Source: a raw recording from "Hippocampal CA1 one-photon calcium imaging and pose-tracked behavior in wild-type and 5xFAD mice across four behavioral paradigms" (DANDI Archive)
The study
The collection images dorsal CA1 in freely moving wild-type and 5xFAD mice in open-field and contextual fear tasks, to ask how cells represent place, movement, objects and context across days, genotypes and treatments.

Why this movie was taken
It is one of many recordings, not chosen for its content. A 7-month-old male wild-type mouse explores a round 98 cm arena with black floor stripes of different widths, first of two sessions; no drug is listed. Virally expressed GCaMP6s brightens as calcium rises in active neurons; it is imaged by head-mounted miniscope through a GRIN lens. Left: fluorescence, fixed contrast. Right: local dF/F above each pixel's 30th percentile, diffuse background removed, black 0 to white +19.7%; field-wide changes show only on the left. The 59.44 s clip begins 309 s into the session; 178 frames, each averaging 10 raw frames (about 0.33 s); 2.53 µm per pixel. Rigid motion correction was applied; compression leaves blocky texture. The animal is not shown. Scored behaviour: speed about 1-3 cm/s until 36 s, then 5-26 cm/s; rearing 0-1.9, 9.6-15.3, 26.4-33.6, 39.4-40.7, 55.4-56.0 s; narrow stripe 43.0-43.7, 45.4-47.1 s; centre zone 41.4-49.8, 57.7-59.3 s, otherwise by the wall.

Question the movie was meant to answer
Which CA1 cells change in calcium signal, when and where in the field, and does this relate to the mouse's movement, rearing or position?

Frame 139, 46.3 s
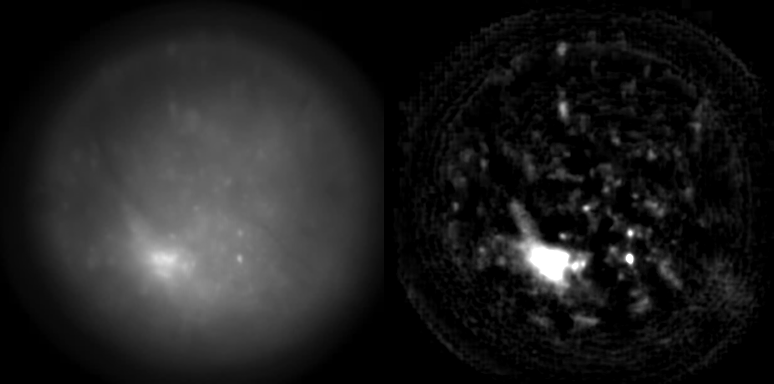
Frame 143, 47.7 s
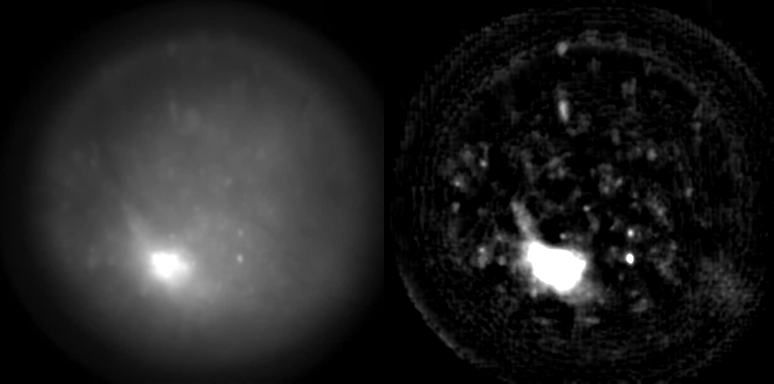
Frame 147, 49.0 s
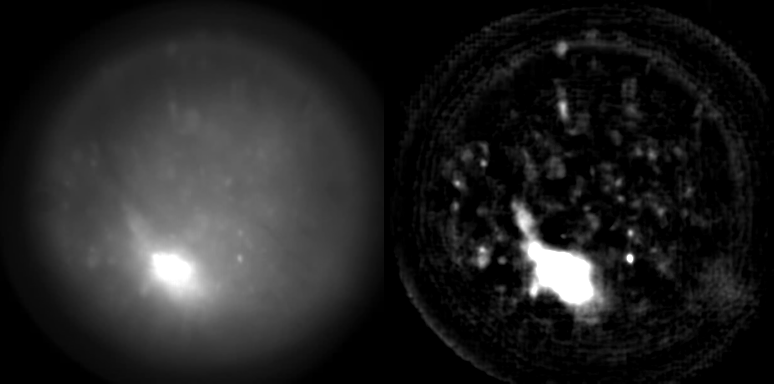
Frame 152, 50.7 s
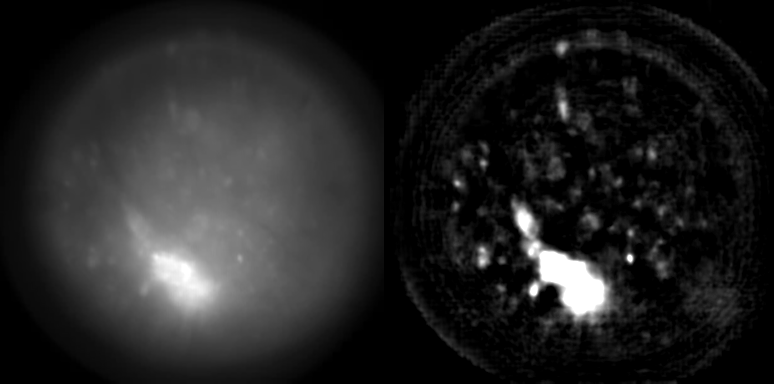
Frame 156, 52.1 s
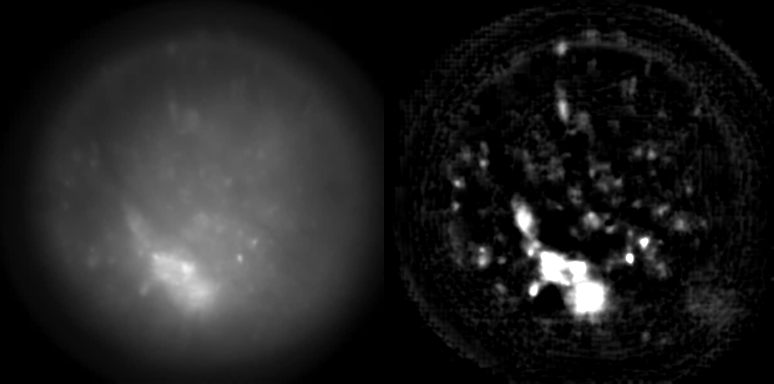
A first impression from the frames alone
A local calcium event ignites abruptly, spreads one way at about 35-40 µm/s, stalls, and recovers broadly in order of recruitment. Frames: small sources join at 45.7 s and a patch many cell bodies wide is saturated in dF/F by 46.3 s, also obvious in raw fluorescence. The far margin advances below the pair until about 50.0 s while the upper margin barely moves. The first-lit end dims first. Known: micro-waves after synapsin-driven expression are reported at 5-25 µm/s [PMC11265795]; cortical spreading depolarisation runs at 33-150 µm/s [PMC5602748] and is described as concentric and followed by depression. Inference: this event fits neither class cleanly. It may be a faster, bounded indicator-linked wave under CAG, a focal epileptiform burst, or a neuron-astrocyte event. It matters because such events could be read as place or centre-zone activity in wild-type controls.

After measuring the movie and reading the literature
A slow calcium wave crosses part of CA1
In one normal mouse, a patch of hippocampus about 140 µm across lit up within a second and its bright zone shifted about 70 µm over four seconds before fading, much like the calcium "micro-waves" already linked to strong viral expression of the calcium sensor, though that cause was not tested here.

Stated first: the cause was not tested. There are no low-titre or transgenic controls, no electrical recording and no cell-type labels, and a continuous wave was not separated from neighbouring groups firing in sequence. What follows rests on one fully timed event, with a clear moving patch in 2 of 6 clips and 2 of 5 mice.

A patch of CA1 lit up at 45.7-46.3 s, shifted and faded. Its raw brightness about doubled. The core clips in frames 141-154, so timing was fitted with those pixels masked. Half-rise times run smoothly from 46.1 to 49.2 s towards the lower right, R2 0.97-0.98. A fixed source does not shift; the real centroid moves 28 px, about 71 µm. The upper edge moves little and the lower edge stops at about 50.5 s. Recovery is less orderly: decay correlates with onset at 0.74-0.88 in unsaturated pixels but 0.52 overall, and its direction differs. Two peaks and near rank-two structure leave sequential groups possible.

Could processing produce it? Averaging ten raw frames cannot make a 3 s delay, but hides fast spiking. One-photon projection mixes depths and could smooth discrete groups into a gradient. The excerpt cuts off the earlier patch's onset and the later aftermath.

The claim that it fits no known class is weak. The leading edge moves at 37 µm/s and half-maximum phase at 53-64, but the patch centroid at 18. The published micro-wave range, 5-25 µm/s, came from manually tracked events, nearest to the centroid figure. Micro-waves are also confined, plateau-like, non-rhythmic and without after-depression; none was seen here in the few seconds left. The vector dose matches their high-incidence condition. CAG promoter, smaller size and faster edge do not match.

Another large patch fades at time 0 with the mouse by the wall. H14 shows a drifting patch at 39.6-43.6 s and other large patches, one stationary. H19 and H02 are ambiguous; H23 and H04's later clip have none in about a minute each.

Kainate waves are field-wide, faster and last minutes; spreading depolarisation shares edge speed but not extent or recovery.

Commitment: a micro-wave linked to the indicator, about 70%, by resemblance. What is new is the setting only. Such patches could contaminate place-coding traces in these two mice; that was not measured. The record does not mention them.

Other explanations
Focal epileptiform burst (about 10%). For: abrupt recruitment of a whole patch. Against: no rhythm at 3 Hz and the mouse keeps moving (26 then 15 cm/s at 48-52 s, record). Fast spiking would be invisible; no LFP.

Two or more neighbouring groups of cells active in sequence, blurred by one-photon light, without a true wave (about 8%). For: two peak maxima and near rank-two structure. Against: smooth onset plane, R2 0.97, and the surrounding haze rising with the patch. Not decided at this resolution.

Astrocytic or mixed wave (about 7%). For: CAG is not neuron-specific (established knowledge). Against: cell-sized sources in the fading patch, but cell type is unknown.

Small aborted spreading depolarisation (about 4%). For: leading-edge speed within 2-9 mm/min, 33-150 µm/s. Against: bounded, half-decay about 3 s after local peak, no after-depression in a short window.

Pure display, scatter or motion artefact (about 1%). Against: visible in raw brightness; a fixed source gives no centroid shift but 28 px is observed; largest rigid correction 2.8 px (record).

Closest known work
Nearest: PMC11265795 (opened), aberrant Ca2+ micro-waves in CA1/CA3 after AAV GCaMP6/7 or R-CaMP1.07. Same: CA1, wild-type mice, GCaMP6s, about 1x10^13 vg/mL, confined, slow, plateau-like, non-rhythmic, no post-wave depression; the authors say other promoters are not excluded. Differs: synapsin, two-photon, 200-300 µm wide, 5-25 µm/s by manual tracking. Left as new: only the setting (CAG, AAV-DJ, one-photon miniscope, freely moving mice, this dataset).

PMC4770289 (opened at the wave passages): kainate in freely moving mice, CA1 microendoscope; field-wide wave at about 1 cm/min (about 167 µm/s), dissipating over 1-3 min. Same: one-photon CA1 wave. Differs: drug-induced, larger, faster, far longer.

PMC10998915 (opened): viral GCaMP6s in dentate gyrus causes seizures. Same: GCaMP6s-linked abnormal activity. Differs: dentate, EEG; no local moving wave in passages read.

PMC5602748 (opened): cortical spreading depolarisation in patients, 2-9 mm/min. Same: leading-edge speed band. Differs: cortex, large spread, depression.

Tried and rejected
Clipping as the cause of the march: rejected, unsaturated pixels alone give the gradient.

SVD test for one stationary source: uninformative. First component 0.918 for the event, 0.849 around a single cell where background also varies; the two-component 98% leaves sequential groups open.

Onset of the time-0 patch: not measurable, it precedes the clip; decay plane R2 0.58 is too poor for a speed.

The 6-10 s crescent of cells as continuation of that patch: seen, not shown to be one wave.

Link to narrow stripe or centre zone: one onset only, not testable.

H02 at 47-50 s: plane R2 0.34, not counted. H19: onset plane R2 0.75 at 12.4 µm/s but the centroid moves only about 5 px, not counted.

H14: plane fit only R2 0.69 at 20.6 µm/s; structured, partly clipped from about frame 131; its later centroid also steps back slightly, and its second patch near (175,37) px stays put.

Two-group against continuous-wave model comparison on unclipped 30 Hz data: needed, not possible here.

